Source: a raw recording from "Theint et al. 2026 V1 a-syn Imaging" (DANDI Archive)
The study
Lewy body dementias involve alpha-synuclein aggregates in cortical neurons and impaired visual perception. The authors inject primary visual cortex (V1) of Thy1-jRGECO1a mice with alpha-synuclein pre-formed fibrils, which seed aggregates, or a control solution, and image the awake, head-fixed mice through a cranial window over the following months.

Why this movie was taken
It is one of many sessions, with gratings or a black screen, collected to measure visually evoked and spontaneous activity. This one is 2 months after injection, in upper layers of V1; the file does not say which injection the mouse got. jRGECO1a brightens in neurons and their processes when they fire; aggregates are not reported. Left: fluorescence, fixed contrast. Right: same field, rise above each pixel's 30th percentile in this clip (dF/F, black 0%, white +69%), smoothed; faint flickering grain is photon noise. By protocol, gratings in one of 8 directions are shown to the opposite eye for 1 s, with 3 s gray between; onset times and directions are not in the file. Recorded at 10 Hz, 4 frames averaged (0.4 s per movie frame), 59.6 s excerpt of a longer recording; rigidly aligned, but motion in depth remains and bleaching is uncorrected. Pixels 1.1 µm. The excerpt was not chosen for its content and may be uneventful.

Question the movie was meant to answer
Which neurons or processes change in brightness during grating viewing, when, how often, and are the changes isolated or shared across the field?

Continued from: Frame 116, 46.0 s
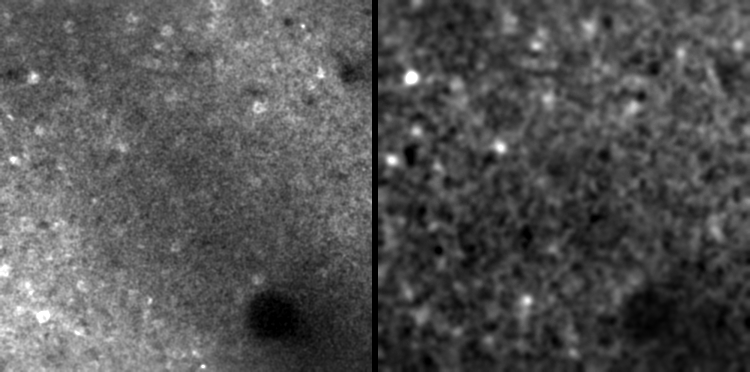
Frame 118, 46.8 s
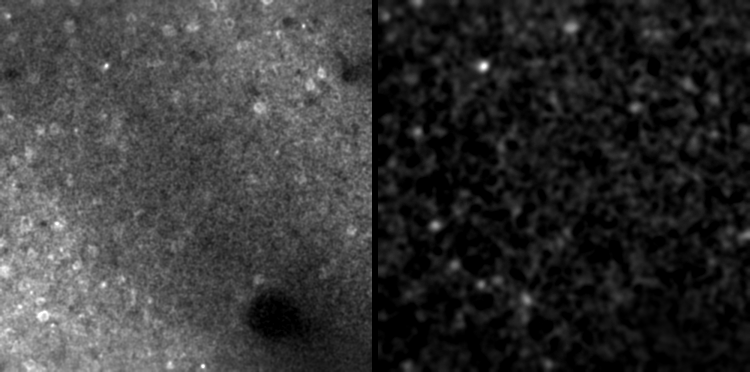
The network drops out of its shared rise in a graded way as the tissue moves back toward its original depth. Neuropil is intermediate at 46.4 s and near baseline across the tissue by 46.8 s, the pace of calcium clearance after shared input. The brightest somata of 46.0 s, in the quieter tissue and at its edge, lose nearly all their signal over the same frames. By 46.8 s the arrangement of rings resembles the one before 38.8 s more than that of the quiet stretch, though it is not fully restored, so part of their loss may be refocusing.

Beside the brighter region, a small soma or swelling stays raised at 46.0 and 46.4 s, when a thin tail, probably a dendrite, shows clearly with it; both weaken by 46.8 s. That course fits calcium clearing after activity, but this structure was also in view during the displaced period, so movement may explain part of it. The compact spot in the quieter tissue flares at 46.8 s. It has done so at 6.4, 14.8 and 23.2 s, when the plane was steady, so it is probably a small cell or swelling that fires repeatedly, shortly after a shared rise.

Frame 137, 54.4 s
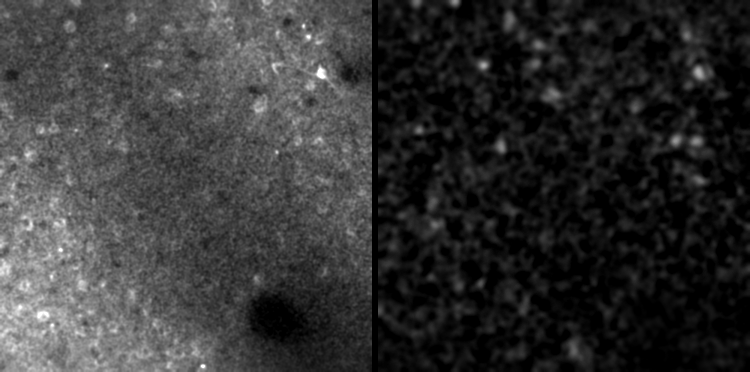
Activity turns from local to shared and back, and one soma in the brighter region gives the strongest sustained response. It becomes very bright at 50.8 s, stays so at 51.2 and 51.6 s and fades by 52.0 s, long after the neuropil has fallen at 51.2 s. Since the sensor decays in a fraction of a frame, the cell must keep spiking for about a second. It is the soma that did this at 18.8 and 30.8 s, and the border soma responds with it again at 50.4 to 50.8 s, so the two probably share a preferred stimulus.

A different soma, beside the large dark gap at the tissue edge, brightens with its process. Soma and process are already in view before the rise, climb from 48.8 s, peak at 50.8 s and drop at 51.2 s, with a weaker return around 53.2 s. A calcium burst spreading into a dendrite is plausible. A soma next to it is raised at 47.6 to 48.4 s and again from 52.0 to 53.2 s, in the quiet intervals, so the two are not locked together. The soma beside the small dark gap fills in at 50.4 s and fades over the next two frames.

The tissue is back at its original depth by 47.6 s. Neuropil is nearly silent at 47.6 to 48.0 s, peaks at 50.8 s, rises again at 52.4 s and peaks at 54.0 s, already falling by 54.4 s. The 50.8 and 54.0 s peaks keep to the 4 s cycle, which favours gratings as the drive.

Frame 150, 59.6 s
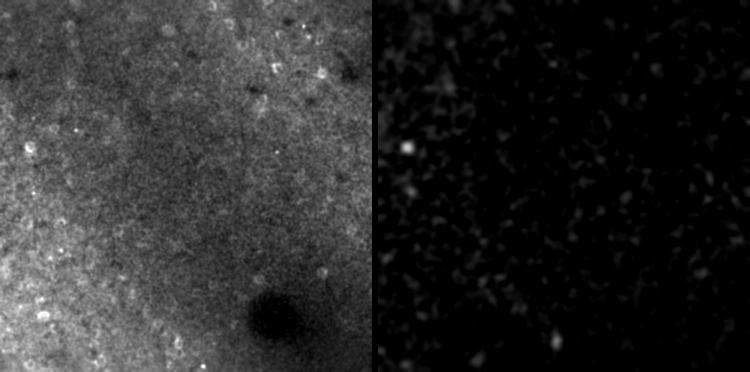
The network alternates between mild shared activity and near silence, while neighbouring neurons brighten in turn. Neuropil falls to near silence by 55.2 s and reaches its lowest level of the minute at 55.6 s. It is raised again from 56.8 s, peaks weakly at 57.6 s, a frame from the 4 s cycle, and subsides with a small bump at 58.8 s before dropping by 59.2 to 59.6 s. The cycle therefore persists, but this response is the weakest apart from that near 42 s.

In the cluster far from the vessel, the soma next to the process-bearing cell flares at 56.8 s and decays over the next two frames, together with the soma near the vessel; both tend to fire while the shared signal is low or only starting. The process-bearing soma brightens at 58.0 s and a third cell at 58.8 s. At the tissue edge a soma active at 10.4 and 22.8 s had flared at 54.8 s, just after the shared rise. At 59.6 s one soma bordering the brighter region lights up almost alone, perhaps bursting, as it did at 4.8 s.

Over this minute, neurons mostly brighten briefly and locally, several of them repeatedly at the same point of a 4 s neuropil cycle. Visual drive is therefore likely, although without onset times arousal locked to the same cycle cannot be excluded.

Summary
In upper-layer V1, excitatory neurons combine thalamic and local cortical input. Their spikes admit calcium, which brightens jRGECO1a in somata, and the neuropil pools this signal from many dendrites and axons. Over this minute the tissue alternated between near silence (for example 8.4, 12.4, 24.0-24.8, 35.6 and 55.6 s) and shared neuropil rises peaking at 2.0, 6.0, 10.8, 14.0, 18.8, 22.0, 26.4, 30.8, 34.0, 38.4, 46.0, 50.8, 54.0 and 57.6 s, up to about 35% above baseline. The vessel gained less than a tenth of that signal, arguing against a light leak. Different neurons brightened briefly over this background.

Rises often collapsed within 0.4-0.8 s. That fits calcium clearance, because jRGECO1a in Thy1 mice halves in about 0.11-0.18 s in V1 under light anaesthesia (PMC6181368). The cells in view were the same at the peaks and troughs of the neuropil. The one large shift in depth ran from 38.8 to about 47 s, and somatic changes there need caution. The best candidates for firing are two somata at the brighter region: the border soma, and one that stayed very bright for about a second or more at 50.8-51.6 s.

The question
The movie answers this in large part. Changes were both isolated and shared: single somata stood out at 0.0, 14.8 and 59.6 s, whereas neuropil rose across the field at intervals of 3.2 to 4.8 s. A 4.0 s rhythm, the grating cycle, accounts for about 39% of the variance of the neuropil signal; another grating session in this mouse shows the same rhythm, and a black-screen session in another mouse does not. Only near 42 s was the expected rise almost absent, while the tissue was displaced. Grating drive is therefore likely, in line with strong, reliable neuropil responses to gratings in mouse V1 (PMC5519560), though arousal locked to the cycle is not excluded. Most somatic signals lasted one or a few frames, and several cells answered only some cycles. Onset times, direction tuning and injection type cannot be read.

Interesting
First, the soma near the vessel was active in the troughs (4.0, 16.0, 27.6, 31.2, 56.8 s): on average it was almost 30% above its surroundings about 2 s after the neuropil peak and at baseline during it. The soma next to the process-bearing cell leaned the same way. They may be suppressed by gratings or respond when they end. Confidence is moderate; onset-aligned imaging with a calcium-insensitive reference dye would test this.

Second, several tiny puncta remained in the raw image at 0.0, 14.8, 26.4, 38.4 and 59.6 s without clear dF/F changes. They could be lysosomal jRGECO1a, which accumulates in cortical neurons, co-localises with LAMP-1 and responds poorly (PMC4846379), or lipofuscin; I am moderately sure they are not activity. Spectral imaging and LAMP1 staining would test this.

Third, active sets recurred. The border soma fired at 6.4, 18.4, 30.4, 38.4 and 50.4 s, and a second soma in the brighter region joined it at 18.8, 30.8 and 50.8 s. Across cells, activity patterns resembled each other most 12 and 32 s apart. Thirty-two seconds is eight grating cycles, so a repeating order of eight directions exciting tuned neurons would explain it. Confidence is moderate to low, as few repeats fit in a minute; the stimulus log would settle it.

